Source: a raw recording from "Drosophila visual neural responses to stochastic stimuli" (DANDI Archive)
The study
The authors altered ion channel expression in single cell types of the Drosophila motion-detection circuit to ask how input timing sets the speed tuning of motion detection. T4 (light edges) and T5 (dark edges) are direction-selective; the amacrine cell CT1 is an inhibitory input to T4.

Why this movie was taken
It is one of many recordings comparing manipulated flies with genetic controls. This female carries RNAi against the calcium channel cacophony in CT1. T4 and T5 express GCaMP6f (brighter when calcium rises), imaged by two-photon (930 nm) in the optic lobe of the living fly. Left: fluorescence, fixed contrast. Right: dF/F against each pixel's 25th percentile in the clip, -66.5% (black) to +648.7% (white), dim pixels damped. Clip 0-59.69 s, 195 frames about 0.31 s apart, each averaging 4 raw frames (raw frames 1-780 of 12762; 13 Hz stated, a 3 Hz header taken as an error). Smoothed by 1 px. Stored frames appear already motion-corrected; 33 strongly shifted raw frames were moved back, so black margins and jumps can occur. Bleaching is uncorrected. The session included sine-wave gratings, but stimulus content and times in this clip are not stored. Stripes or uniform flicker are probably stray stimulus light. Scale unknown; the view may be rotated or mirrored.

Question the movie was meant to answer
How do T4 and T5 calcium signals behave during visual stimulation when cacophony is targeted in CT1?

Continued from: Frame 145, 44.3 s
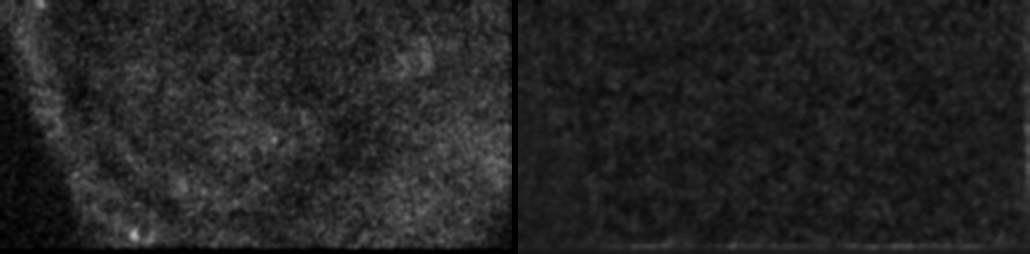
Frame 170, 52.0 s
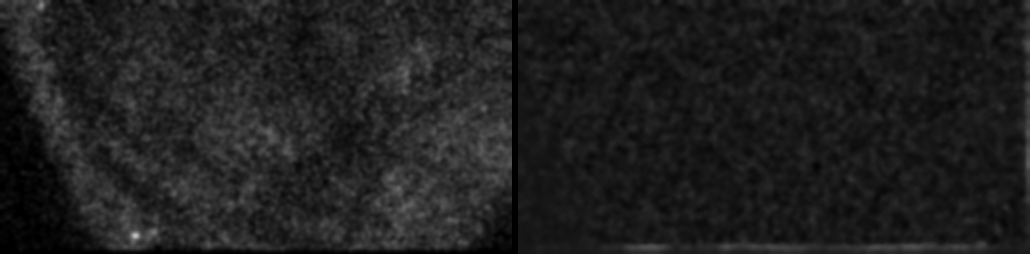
A weak wave crosses the T4/T5 population from the far side toward the edge band. GCaMP6f rises slightly beyond and along the far rim at 46.2 to 46.5 s, in the middle of the tissue at 46.8 s, and then in a patchy cluster of fine neurites or terminals set inward from the edge band, at 47.4 to 48.0 s. By 48.6 s the dF/F rise is gone. The persistent spot and edge band hold their places, so this is brief calcium entry and clearance passing along the columns.

Light outside the tissue falls over the same seconds, from about 45 to 51 s, so a dark edge is probably sweeping the screen in the same direction as the bright edge at 34–36 s. T5 carries dark edges in other work [PMC5582866], so these are probably T5 processes. Other flies in the dataset respond at this time, most of them in the same order, which argues against spontaneous firing.

The rise is again far smaller than the bright-edge response. The two other flies with this knockdown, like the controls, show a smaller gap between bright and dark, so the weakness is probably specific to this fly or plane. The population is at rest by 52.0 s.

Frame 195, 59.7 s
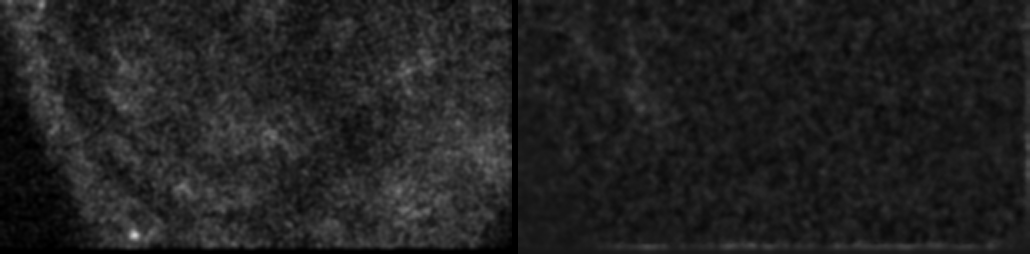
The T4/T5 population stays at rest through 59.4 s, then a few neurites just inside the edge band show a weak GCaMP6f rise at 59.7 s, the last moment of the clip. A patchy inner strand brightens in fluorescence with a matching, faint dF/F rise, and a fainter line appears in dF/F closer to the band. The rise began within the last 0.3 s and is coherent along the arbor, unlike the isolated specks at 53.2 and 54.5 s.

These neurites overlap those that opened the first bright wave at 11.1 s, and light outside the tissue has again been creeping up for about 2 s. The likeliest cause is another bright edge entering the screen and reaching the same patch of visual space, so that T4 calcium is beginning to rise. Other flies in the dataset also respond in the last two to three seconds, though in patterns that suggest a different direction of motion. The persistent spot holds its place, which argues against a displacement, but the clip ends before the response can develop.

The cells remain responsive to the end. Without a matched control for this plane, the size of the CT1 knockdown's effect remains untested here.

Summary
T4 and T5 compare delayed signals from neighbouring points in space to detect motion. CT1 normally inhibits T4 column by column, and loss of cacophony should reduce or retime its GABA release. GCaMP6f reports the result as calcium in T4 and T5.

Four waves of calcium crossed the retinotopic columns, separated by quiet. A strong one ran from the edge band to the far rim at 10.8–14.2 s; a weak one followed the same course at 23.1–25.2 s. A strong one ran back from the far rim to the edge band at 33.5–36.6 s, and a weak one did so at 46.2–48.3 s. Each place was active for about 0.6 s in the strong waves, which took about 1.5 s between their peaks at the edge band and the rim. Light outside the tissue rose with the strong waves and fell with the weak ones, so they were probably bright edges driving T4 and dark edges driving T5. The large image jumps at 11.7–12.9 and 34.5–34.8 s were probably alignment that followed the bright activity: unaffected tissue kept its resting pattern within a few pixels. Another rise began at 59.7 s, and a weak general one occurred at 0.3 s.

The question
In this fly with cacophony targeted in CT1, T4 and T5 still respond to probable edges, in retinotopic order, to opposite directions, and return to rest within about a second at each place. No stimulus record is stored, but five other flies, two of them controls by label, show the bright-edge sweeps at the same times and in the same order, and dark-edge responses at matching times. The knockdown therefore abolished neither responses nor their order. Whether it changed amplitude, direction selectivity or speed tuning is not answered: imaging planes and contrast differ between flies, the strongest signals saturate, the controls are not CT1 controls, T4 and T5 are not separated, and no grating at known speed was identified. Quiet periods exclude large fluctuating spontaneous activity, though dF/F hides a steadily raised baseline.

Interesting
First, the arbors lit by the returning bright edge lay farther from the edge band than those lit by the outgoing one, over most of the map. They are probably lobula plate layers of opposite preferred direction. Confidence is moderate; both directions at known angles, with a layer marker, would test it.

Second, the edge band showed dim-centred profiles at 35.4 and 36.0 s with strands running inward, and it lit in step with the arbors. It is probably the layer of T4/T5 cell bodies with their fibres. Confidence is moderate; a nuclear marker and a depth stack would test it.

Third, dark edges evoked about a tenth of the bright-edge signal here, a larger gap than in the other flies, including two with the same knockdown. The plane or expression is the likelier cause; confidence in any CT1 link is low. T4-only and T5-only lines with CT1 controls would test it.

